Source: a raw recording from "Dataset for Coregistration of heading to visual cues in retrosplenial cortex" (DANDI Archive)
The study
The authors image calcium activity through a cranial window in retrosplenial cortex of awake, head-fixed mice, in local neurons or incoming axons, to ask how this region relates the sense of heading to visual landmarks. A motor turns an air-floated circular chamber with wall cues around the mouse, which walks along with the floor while its head stays still.

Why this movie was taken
It is one of many recordings, not chosen for what it shows. Female mouse SKKS093; identical cues on opposite walls; lighting during the clip not recorded. One grey panel shows two-photon fluorescence of axons and boutons from the anterodorsal thalamic nucleus, virally labelled with GCaMP (6s in the file, 7b in the paper), brighter when an axon is active. Chamber still 0-3.8 s at heading about 134 degrees, then turning at about 20 degrees/s to the end; back at the starting heading at 22.1 and 40.1 s. The excerpt lasts 53.7 s: 180 frames, 0.3 s apart, each averaging 3 raw frames. Pixels 1.82 µm (field about 690 µm), binned 2x2, lightly smoothed, fixed contrast; no motion or bleaching correction. The picture may be rotated or mirrored.

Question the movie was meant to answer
Does fluorescence of these axons and boutons change when the chamber turns, where, and is any change related to heading?

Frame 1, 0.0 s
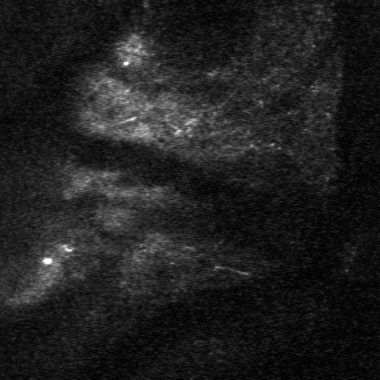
Axons from the anterodorsal thalamic nucleus end here in retrosplenial cortex, carrying the head-direction signal from thalamus to cortex. In other work, most cells of this nucleus fire when the head points in one preferred direction, and vestibular input, self-motion and visual landmarks keep that tuning anchored. Each spike lets calcium into the axon and its boutons, the swellings that release glutamate onto cortical neurons, and GCaMP reports that calcium with a lag of tenths of a second or more. Here the head is fixed and the chamber will turn, so vestibular input stays silent while cues and walking signal rotation. Identical cues on opposite walls make headings 180 degrees apart look alike.

Now the chamber is still near 134 degrees. Labelled axons form a fine, patchy haze of fibres too dense to separate, with a few resolved stretches of axon and several compact bright spots, probably boutons or swellings. The dark band dividing the labelled patches is probably the shadow of a surface vessel, so darkness there need not mean absent axons. Bright structures could belong to cells tuned near this heading, but strong expression or high resting calcium would look the same; one frame cannot separate these.

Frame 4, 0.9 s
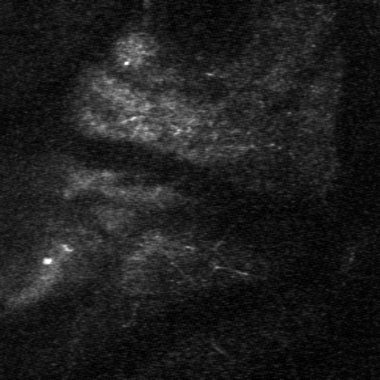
With the chamber still, the signal in these thalamic axons is already falling almost everywhere: by 0.9 s the haze, the isolated patch and the tissue below the vessel shadow have lost about 6-9% of their GCaMP fluorescence, and the brightest swelling dims slightly too. Calcium left from earlier firing could be clearing as the mouse rests, because a steady heading need not mean steady population drive. A settling focal plane or a change in blood volume above it could also dim everything together, so the cause is open.

Finer axons change as well. Several thin fibres become visible by 0.9 s in the dim tissue well beyond the vessel shadow, while fine puncta and a V-shaped pair of fibres on its other side lose definition; the short axon below the shadow stays clear. Calcium could rise in some axons and fall in others, or a small depth shift could bring different axons into focus. Either way, individual fibres appear and vanish without any change in heading, so during the turn they will be weak evidence of tuning unless they recur at the same heading.

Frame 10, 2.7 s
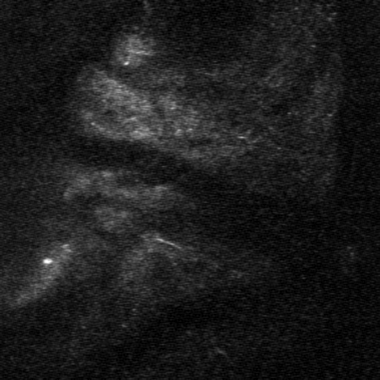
These thalamic axons keep losing signal together while heading stays fixed: by 2.7 s the densest haze and the isolated patch are about 16% below their level at the start, and the brightest swelling has dimmed by a fifth or more. Falling population activity after earlier movement would do this, and so would a slow change of depth.

Against that decline, one axon probably fires. A short piece below the vessel shadow is joined by a longer stretch at 1.2 s; this stretch is brightest near 1.8-2.4 s and then starts to dim in place. Filling within a frame or so and fading more slowly is what GCaMP shows after a brief burst. Its far end drops out by about 2.1 s while the rest stays bright, so a slanting axon in a slightly drifting plane remains possible. The straight axon beside it, clear until 0.9 s, fades by about 1.8 s, and the swelling beside the brightest one loses about a third of its brightness. All this happens before any turn.

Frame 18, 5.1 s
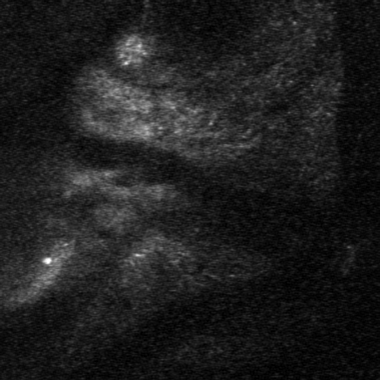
Turning brings a collective rise in these thalamic axons. The decline continues to 4.2 s, and then, within about 1 s and 20 degrees of turning, the haze brightens by about 17%, the isolated patch by 21%, and the tissue below the vessel shadow and the distant tissue by 16-17%. The brightest swelling rises by over a third. Axons tuned to one new heading would be sparse, so a rise shared by every labelled area fits better with turning, walking or arousal raising population activity. Four other recordings of these axons, begun at other headings, also dim while the chamber is still and brighten as it starts, which argues against heading as the cause.

A non-neural share is likely. The tissue also moves sideways by about 1 µm at onset, and boutons can brighten or dim when the focal plane shifts by a few microns (PMC7318612). Blood-flow changes alone moved activity-independent fluorescence by only about 1% on average in cortical neurons at running onset (PMC12119086). The stretch below the vessel shadow fades through 4.5 s, and a short bright piece stands out nearby by 5.1 s.

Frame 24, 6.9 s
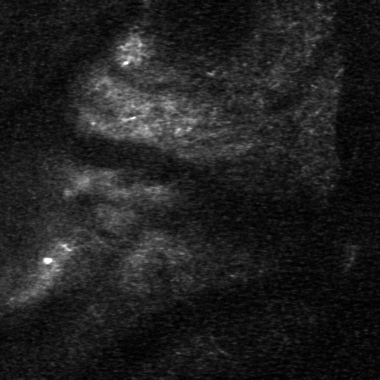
A small set of thalamic axons that was lit at the very start lights up again. By 6.6-6.9 s, about 53-59 degrees into the turn, a short streak in the densest haze, a cluster of puncta farther along it and a bent piece beside the brightest swelling stand out. The same three structures were bright at 0.0-0.9 s and faded while the chamber was still. Their return suits renewed firing of the same axons, but heading differs by almost 60 degrees between the two appearances, so it does not point to sharp heading tuning. Movement or arousal returning with the turn could re-excite them, or the focal plane could have come back close to its starting depth.

The overall rise that followed turn onset has held rather than collapsed: the haze and isolated patch stay as bright as at 5.1 s or brighter, although individual puncta differ from frame to frame. A spot at the edge of the isolated patch also strengthens from about 6.0 s. A thin fibre appears in the dim distant tissue by 6.9 s, so some change of focus cannot be excluded.

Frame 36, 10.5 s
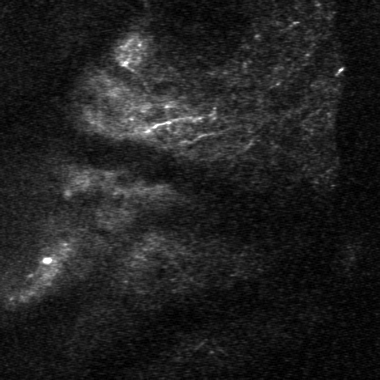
Several thalamic axons become active almost together between 6.9 and 7.8 s, about 60 to 77 degrees into the turn. Two long axons in the densest haze light up along most of their visible length; the upper, beaded with probable boutons, holds a plateau to 10.5 s while the lower has begun to dim. At 7.2-7.5 s a compact group of three boutons below the vessel shadow also flashes, then fades over about 2 s. Rapid filling of whole axons and slower fading in place is the shape of a GCaMP response to firing, and few structures are lost as these appear, as a jump to another depth would require.

A bouton at the lower edge of the haze, where the upper axon ends, brightens more gradually from about 8.4 to 10.5 s (89 to 131 degrees). A thin fibre running from the isolated patch emerges by 7.8-8.1 s, and crossed fibres sharpen in the dim distant tissue.

The small group I linked at 6.9 s splits: its streak weakens by 8.7 s and the bent piece fades by 9.3 s, so those axons probably were not one co-active set. Return of the two long axons near 25.8 s would favour tuning; return near 16.6 s could reflect the matching opposite cue.

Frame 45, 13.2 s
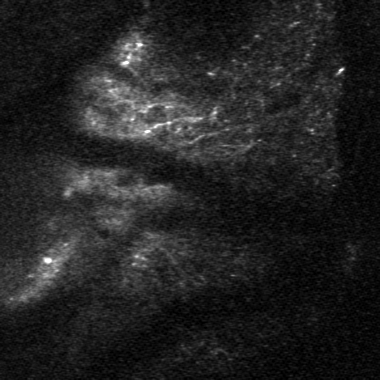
Thalamic axons in several places brighten together as heading passes about 180 degrees from its start, where the cues again match. Between 12.6 and 13.2 s the isolated patch and the labelled band just below the vessel shadow gain about 12-15%, and the haze somewhat less. An arched fibre just above the two long axons strengthens through this interval, and a compact spot beyond the haze is clear by 12.3 s. The three boutons below the shadow that flashed near 7.5 s light up again at 13.2 s, in the same arrangement. Their two onsets are about 115-120 degrees apart, which does not fit one narrow preferred heading.

A broad rise in drive would brighten many areas at once, but so could movement or a small depth shift: the brightest swelling dims slightly at the same time, and the isolated patch's thin fibre fades.

The upper long axon dims only modestly and the lower stays visible, so their signal has lasted about 115 degrees of turning. That is long for one narrowly tuned cell, even with slow GCaMP decay. The bouton at the haze's lower edge stays bright. Return of the new boutons near 31 s, but not 22 s, would favour heading over cue view.

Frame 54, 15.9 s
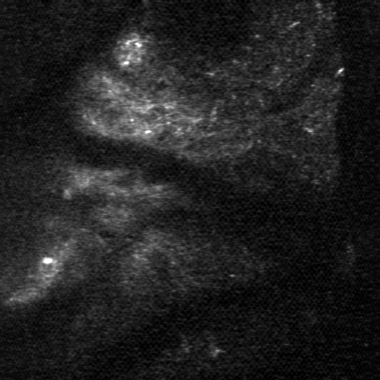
Calcium is probably falling in the two long axons as heading moves from about 185 to 240 degrees past its start, as expected if the head-direction cells they belong to are leaving their preferred range. Both stay clear to 13.8 s, then thin and break up from 14.1 s, and are nearly lost in the haze by 15.9 s. That slow fade in place suits GCaMP decay. The bright bouton at the upper axon's end does not fade with it. A larger bouton could hold more signal than the thin shaft, but it may also belong to a different axon that is still firing.

The three boutons below the vessel shadow behave like a brief burst: they stay bright to 14.1 s, weaken at 14.4 s and are mostly gone by 15.6 s. Meanwhile the isolated patch fills with more puncta from about 14.4 s, and a compact bright piece emerges in the distant tissue at 14.1 s. These opposite changes, each with its own timing, rule out a uniform loss of signal and favour separately active axons, although drift through tilted tissue could still contribute.

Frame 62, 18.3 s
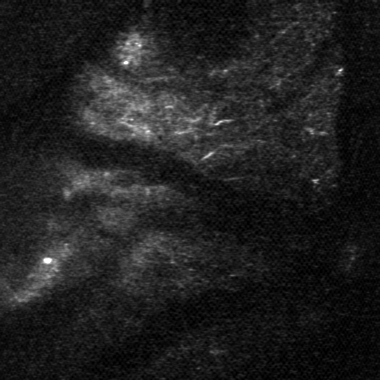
Two more thalamic axons probably become active as heading moves from about 255 to 285 degrees past its start. An oblique stretch at the edge of the vessel shadow emerges by 17.1-17.4 s, peaks near 18.0 s and is dimming slightly by 18.3 s. A curved piece deeper in the haze appears at 18.0 s and strengthens. Both brighten in place within about 0.6-0.9 s, which fits calcium filling an axon during a burst.

A thin arching fibre near the isolated patch sharpens around 17.1 s then weakens, the compact distant piece fades, and another faint fibre appears near the vessel. Each could be a weaker response of another axon or a small change of depth. The brightest swelling stays steady, and so does the bouton at the haze's lower edge, now bright for about 150 degrees.

The two long axons do not clearly brighten again around 16.6 s, so this pass gives no support for a response to the matching opposite cue. Return of the new pieces near 36 s, but not 27 s, would favour heading.

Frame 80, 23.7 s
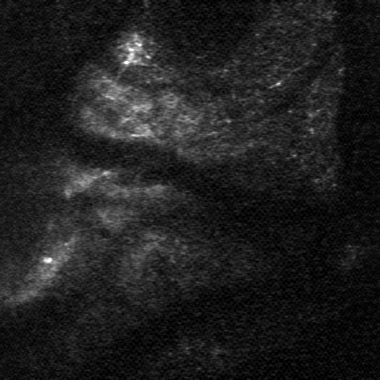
The thalamic axons pass their starting heading without repeating the pattern seen there before. Between 22.8 and 23.7 s, up to about 34 degrees beyond it, the isolated patch fills with bright puncta and parts of the fibre haze sharpen. The patch also brightened near this heading at 5.1 s, but different puncta within it are lit now, so different boutons are active and this is not a match. Thin fibres beside the patch come into view at 23.7 s, and the brightest swelling looks slightly smaller and dimmer, so a focal shift could contribute. No distinct straight axon returns below the vessel shadow around 22.1 s.

Within the patch, an oblique piece lights up by 19.5-20.1 s and lasts to 21.9 s, probably a brief active period in one axon. The oblique stretch near the vessel fades slowly from its peak at 18 s, as expected after firing stops. The curved piece fades by 21.3 s and brightens again at 21.9 s, probably a second burst. The bouton at the haze's lower edge, bright since about 10 s, has dimmed back into the haze by 22.8 s. If it belongs to a head-direction cell, that cell's preferred range ended before the starting heading.

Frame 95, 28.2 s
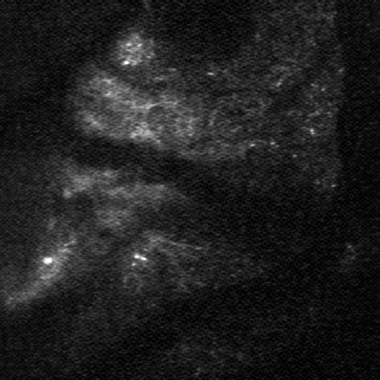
Thalamic boutons in the isolated patch reach their strongest joint signal near 24.3-25.2 s (46 to 64 degrees past the starting heading), when a streak along the haze's lower edge also lights up; both then fade over a second or two. Their labelled surroundings hardly change, so a few axons firing is likelier than a general rise.

A second set follows well below the vessel shadow: a compact group of three boutons emerges by 27.6 s, about 112 degrees past the start, and is bright by 28.2 s. It has the same positions and arrangement as the group that lit up near 7.5 s (about 70 degrees) and 13.2 s (about 185 degrees), so these are very probably the same boutons. They are clearly active in repeated bursts, but at headings that differ widely, which argues against a single sharp preferred heading. A thin fibre appears beside them.

The two long axons give no convincing repeat. Short fibre pieces cross their haze at 25.2-25.8 s, and one near its middle is clear at 27.6-28.2 s, but neither axon reappears along most of its length.

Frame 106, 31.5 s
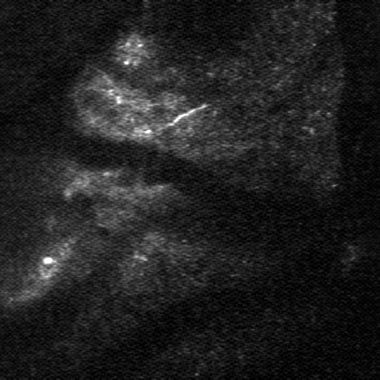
A thalamic axon probably fires a strong burst at the end of this interval. About 90 µm of it, crossing the fibre haze, is absent at 30.9 s, half bright at 31.2 s and fully bright along its length by 31.5 s, roughly 189 degrees past the starting heading. This near-simultaneous filling is what a spike train would produce, and no comparable set of structures disappears, as a depth shift would require.

Earlier, near 28.5-29.4 s (130 to 148 degrees), several short pieces in the haze brighten while the three boutons below the vessel shadow reach their peak, so a few axons are probably active together. The boutons stay bright to about 29.7 s, then fade by 31.5 s, as GCaMP decay after firing would look. They are dimming at the heading where they lit up near 13.2 s, so this pass does not repeat the first for them.

The bouton at the haze's lower edge does repeat. It brightens from about 28.8-30 s and is strong by 31.5 s (189 degrees), a heading where it was also strong in the first turn, after staying dim between about 15 and 110 degrees. The new axon's return near 49.5 s would be needed to support tuning of that axon.

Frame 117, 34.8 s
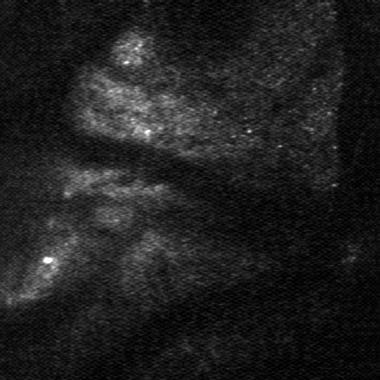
The axon that lit up at 31.5 s has probably stopped firing, and pumps and buffers are clearing its calcium. It holds most of its brightness to 32.1 s (about 201 degrees past the starting heading), dims in place along its whole length by 32.7 s, is a thin trace at 33.0-33.3 s and is nearly gone by 33.6 s. Filling in about 0.6 s followed by a fade with a time constant of about 1.5 s suits a spike burst reported by GCaMP. A head-direction cell briefly crossing its preferred range would do this.

The bouton at the haze's lower edge follows another course: it stays compact and near its maximum through 34.8 s (254 degrees), as it did at these headings in the first turn. Such a long plateau suits a broadly tuned cell smoothed by the reporter.

By 34.8 s the fibre haze has lost its fine strands while new puncta stand out beyond it, so other axons change activity or depth. Around 15.9 s, near this same heading, fibres also dissolved into haze. Such recurrence could be tuning, but movement repeating with each turn could shift the brain too, so recurrence alone is weaker evidence than I implied.

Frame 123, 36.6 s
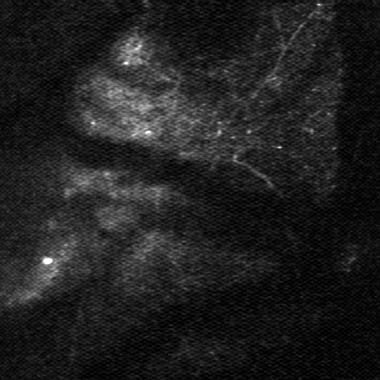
A thalamic axon with several branches, or a few axons together, probably fires at the end of this interval. Until 36.3 s the haze and boutons change little. By 36.6 s, about 291 degrees past the starting heading, a fibre roughly 200 µm long with a side branch crosses the dim distant tissue, a curved axon with a hooked end stands out at the edge of the vessel shadow, and a thin fibre begins to show beside the isolated patch. An action potential would invade all branches of one axon within milliseconds, so widely separated pieces that brighten within the same 0.3 s could be one arbor; their connections are not visible here.

A jump to another depth is less likely. It should remove as many structures as it adds, yet almost nothing disappears: puncta lying between the distant fibre and the curved axon stay exactly where they were, and the haze keeps its brightness.

The curved axon lies more than 30 µm from the oblique stretch seen near 17-18 s, so it is another fibre. Neither that stretch nor the curved haze piece returns near 36 s, so their predicted repeat fails. The bouton at the haze's lower edge is still bright.

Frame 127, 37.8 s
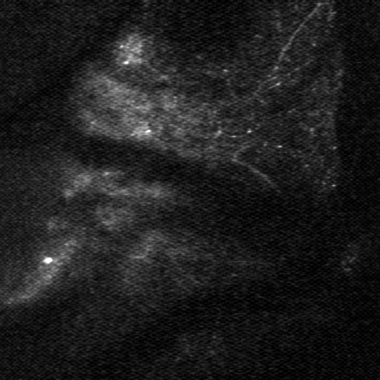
The fibres that lit up together are now losing calcium together, as heading moves from about 290 to 316 degrees past its start. The long distant fibre, the curved axon and the thin fibre beside the isolated patch peak at 36.9-37.2 s and have each lost almost half or more of their signal by 37.8 s. A shared onset followed by a matched fade, slower than the rise, is what one branched axon would show after a single burst; a few axons driven together would look similar. Each dims along the course it had when it appeared, and neighbouring puncta stay in place, so a wandering focal plane is not needed to explain it.

The hooked end of the curved axon weakens first, and a faint extra limb beside it shows at 37.8 s, probably a thin neighbouring branch or a slight change of depth. The fibre beside the isolated patch runs along a different course from those that appeared there near 8, 17 and 23.7 s, so it is probably another axon.

The bouton at the haze's lower edge is starting to dim.

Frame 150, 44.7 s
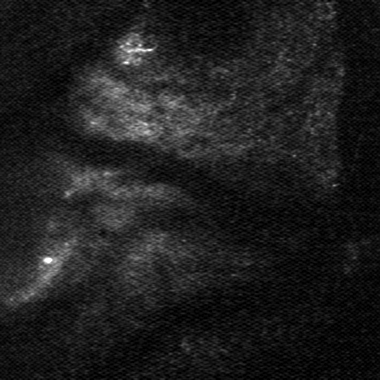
A fibre about 50 µm long in the isolated patch, probably one thalamic axon, fires near the end of this interval. It crosses the patch and continues past its edge; it is absent at 43.5 s, faint by 44.1-44.4 s and bright by 44.7 s, about 93 degrees past the starting heading. Neighbouring haze changes little, so a spike burst filling one axon with calcium is far likelier than a focal shift. No matching fibre was seen in the patch near 26.7 s, so tuning is unsupported.

The patch does not repeat its earlier behaviour near 26-44 degrees. An oblique piece in it is bright from 41.4 to 42.3 s, but the patch as a whole hardly brightens, and its lit puncta match neither of the earlier passes.

The fibres that flashed at 36.6 s finish fading by about 39 s. The bouton at the haze's lower edge dims again by 40.2-40.8 s, as heading passes its start, and stays dim to about 87 degrees. It also faded on reaching this heading after the first turn, so its bright and dim ranges now agree across two turns. The two long axons do not return around 43.8 s, further weakening the case for their heading tuning.

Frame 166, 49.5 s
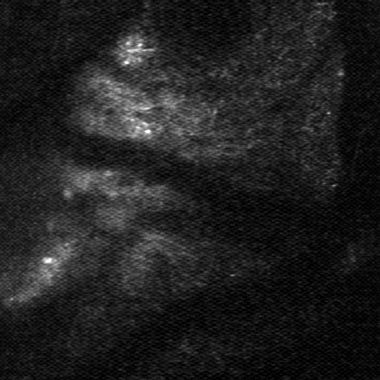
The axon crossing the isolated patch probably fires two bursts. Its signal peaks around 45.3-45.9 s, falls to less than half by 47.7 s (153 degrees past the starting heading), then rises again at 48.6-48.9 s (about 171-177 degrees) before dimming once more by 49.5 s. Both rises are faster than the falls, as GCaMP shows when firing stops and calcium clears.

The bouton at the lower edge of the haze brightens for the third time, from about 45.6-47.1 s to a strong spot by 49.5 s (110 to 189 degrees), again after being dim below 100 degrees. It is in the same place on each turn, once per turn although the opposite cues look alike. That is the best candidate here for a head-direction cell's bouton, although three passes are few. A short streak beside it sharpens by 45.6 s.

From about 48 s the haze, the patch and the tissue below the vessel shadow also brighten together by roughly 10%, so some shared drive or movement is superimposed.

At 49.5 s only a short piece stands out in mid-haze, not the roughly 90 µm axon seen at 31.5 s, so the predicted return fails and tuning of that axon is unsupported.

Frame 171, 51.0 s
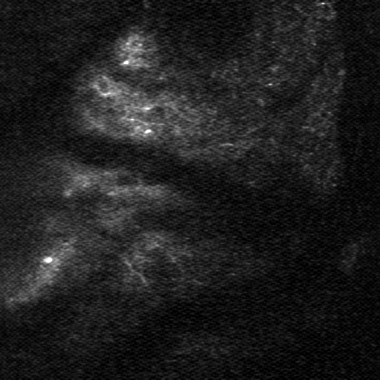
A fibre in the isolated patch loses the last of its GCaMP signal while others emerge in the haze, as heading moves from about 189 to 219 degrees past its start. The patch fibre is weak by 50.1 s and unresolved by 50.4 s, while a bouton at the patch edge stays bright, so calcium clearance after its second burst is the simplest reading.

At the haze's far end, thin fibres form a loop about 30 µm across around a dark core by 50.1 s and stay bright to 51.0 s. They may skirt an unlabelled cell body or small vessel; firing could have lit them, though no loop was noted at this heading in earlier turns.

By 51.0 s, a thin fibre below the vessel shadow and a short streak at the haze edge are sharp; either firing or a small depth change could show them. The bouton at the haze's lower edge stays near its maximum, as it did at these headings in both earlier turns. High resting calcium alone would not explain it, because the same bouton was dim for the first quarter of this turn.

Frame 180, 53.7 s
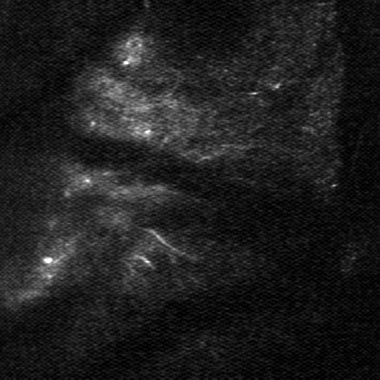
Thalamic axons below the vessel shadow probably become active as heading moves from about 219 to 272 degrees past its start. An axon visible for about 90-100 µm is absent at 52.8 s, faint at 53.1 s and bright by 53.4 s, as a spike burst would produce. Beside it, the bouton group that lit up near 7.5, 13.2 and 28 s brightens again from 52.2 s and by 53.4 s merges into a short curved piece. Its onsets, near 65, 185, 112 and 243 degrees, share no single heading.

A bouton nearer the vessel and a fibre along the vessel's opposite edge also appear by 53.4 s, while the loop has dissolved into haze. The vessel-edge fibre emerges at nearly the heading of the first turn's oblique stretch, but it lies about 10 µm away and no match appeared in the second turn, so this is weak evidence of tuning. A depth change could add to these appearances.

The lower-edge bouton remains bright to the end, as it did here in both earlier turns. Over the movie, local firing is well supported. One bouton, perhaps with a fainter neighbour, follows heading across three turns; most resolved axons do not.

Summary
Anterodorsal thalamic axons carry the head-direction signal to retrosplenial cortex. With the head fixed, only cues and walking can move that signal as the chamber turns. Spikes admit calcium into axons and boutons, and GCaMP reports it late and smoothed.

While the chamber was still, fluorescence fell almost everywhere, by about a fifth in the haze, reaching its minimum at 4.2 s. Within about 1 s of turning it rose by 16-21% in every labelled area and then stayed up. On top of this, sparse axons lit up and faded in place: two long axons at about 7-16 s, a three-bouton group at 7.5, 13.2, 28 and 52.2 s, an axon about 90 µm long at 31.5 s, several separated fibres together at 36.6 s, a patch fibre with bursts at 45.5 and 48.8 s, and an axon below the vessel shadow at 53.4 s. Most rose within a second and faded more slowly, few structures vanished as they appeared, and neighbours kept their places. Firing therefore explains them better than drift, though small depth changes cannot be excluded.

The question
Fluorescence does change when the chamber turns. There is a rise across the whole field at onset, then local events in scattered boutons and axons. Four other recordings of these axons, begun at other headings, also dim while still and brighten as turning starts, so the rise follows movement, cue motion or arousal rather than heading. Focus and blood flow may add to it.

A relation to heading appears in one place. A bouton at the lower edge of the haze was dim from about 0 to 100 degrees past the start and bright from about 120-160 to 320 degrees in both full turns, and again from about 130 degrees to the end of the partial third (272 degrees). Its signal centres near 230 degrees, a chamber heading close to 0. It peaked once per turn, not twice, so it did not simply follow the matching opposite cues. Three turns are few and many structures were compared, so this is suggestive. Most other axons did not repeat: the long axons did not return near 25.8 or 43.8 s, nor the 31.5 s axon at 49.5 s, and the isolated patch lit different puncta each time it passed 26-44 degrees.

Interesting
1. The lower-edge bouton kept its position while its signal rose and fell smoothly over about half a turn, broader than a narrowly tuned cell would give at 20 degrees/s, even with slow GCaMP decay. It could reflect broad tuning, or several boutons of similar preference blurred together. Its signal did not follow the brightest swelling or sideways tissue movement. I am fairly confident of the recurrence, less of its cause. Many turns in both directions, with one cue removed, would test it.

2. At 36.6 s a forked fibre about 200 µm long, a curved axon and a fibre beside the isolated patch brightened together and faded together, with time constants of about 1.0-1.2 s. They could be branches of one thalamic axon, whose spikes would reach a wide stretch of cortex at once, or a few co-active axons. I favour one arbor slightly. Tracing the fibres in a depth stack, or sparse labelling, would decide.

3. The brightest swelling, roughly 10-15 µm across, dimmed by over a third while the chamber was still and recovered within about 2 s of turning. It is large for a bouton and could be an injured axon swelling or a labelled cell body. Its change could be calcium, or a depth shift affecting everything. A calcium-independent marker in the same axons would separate the two.

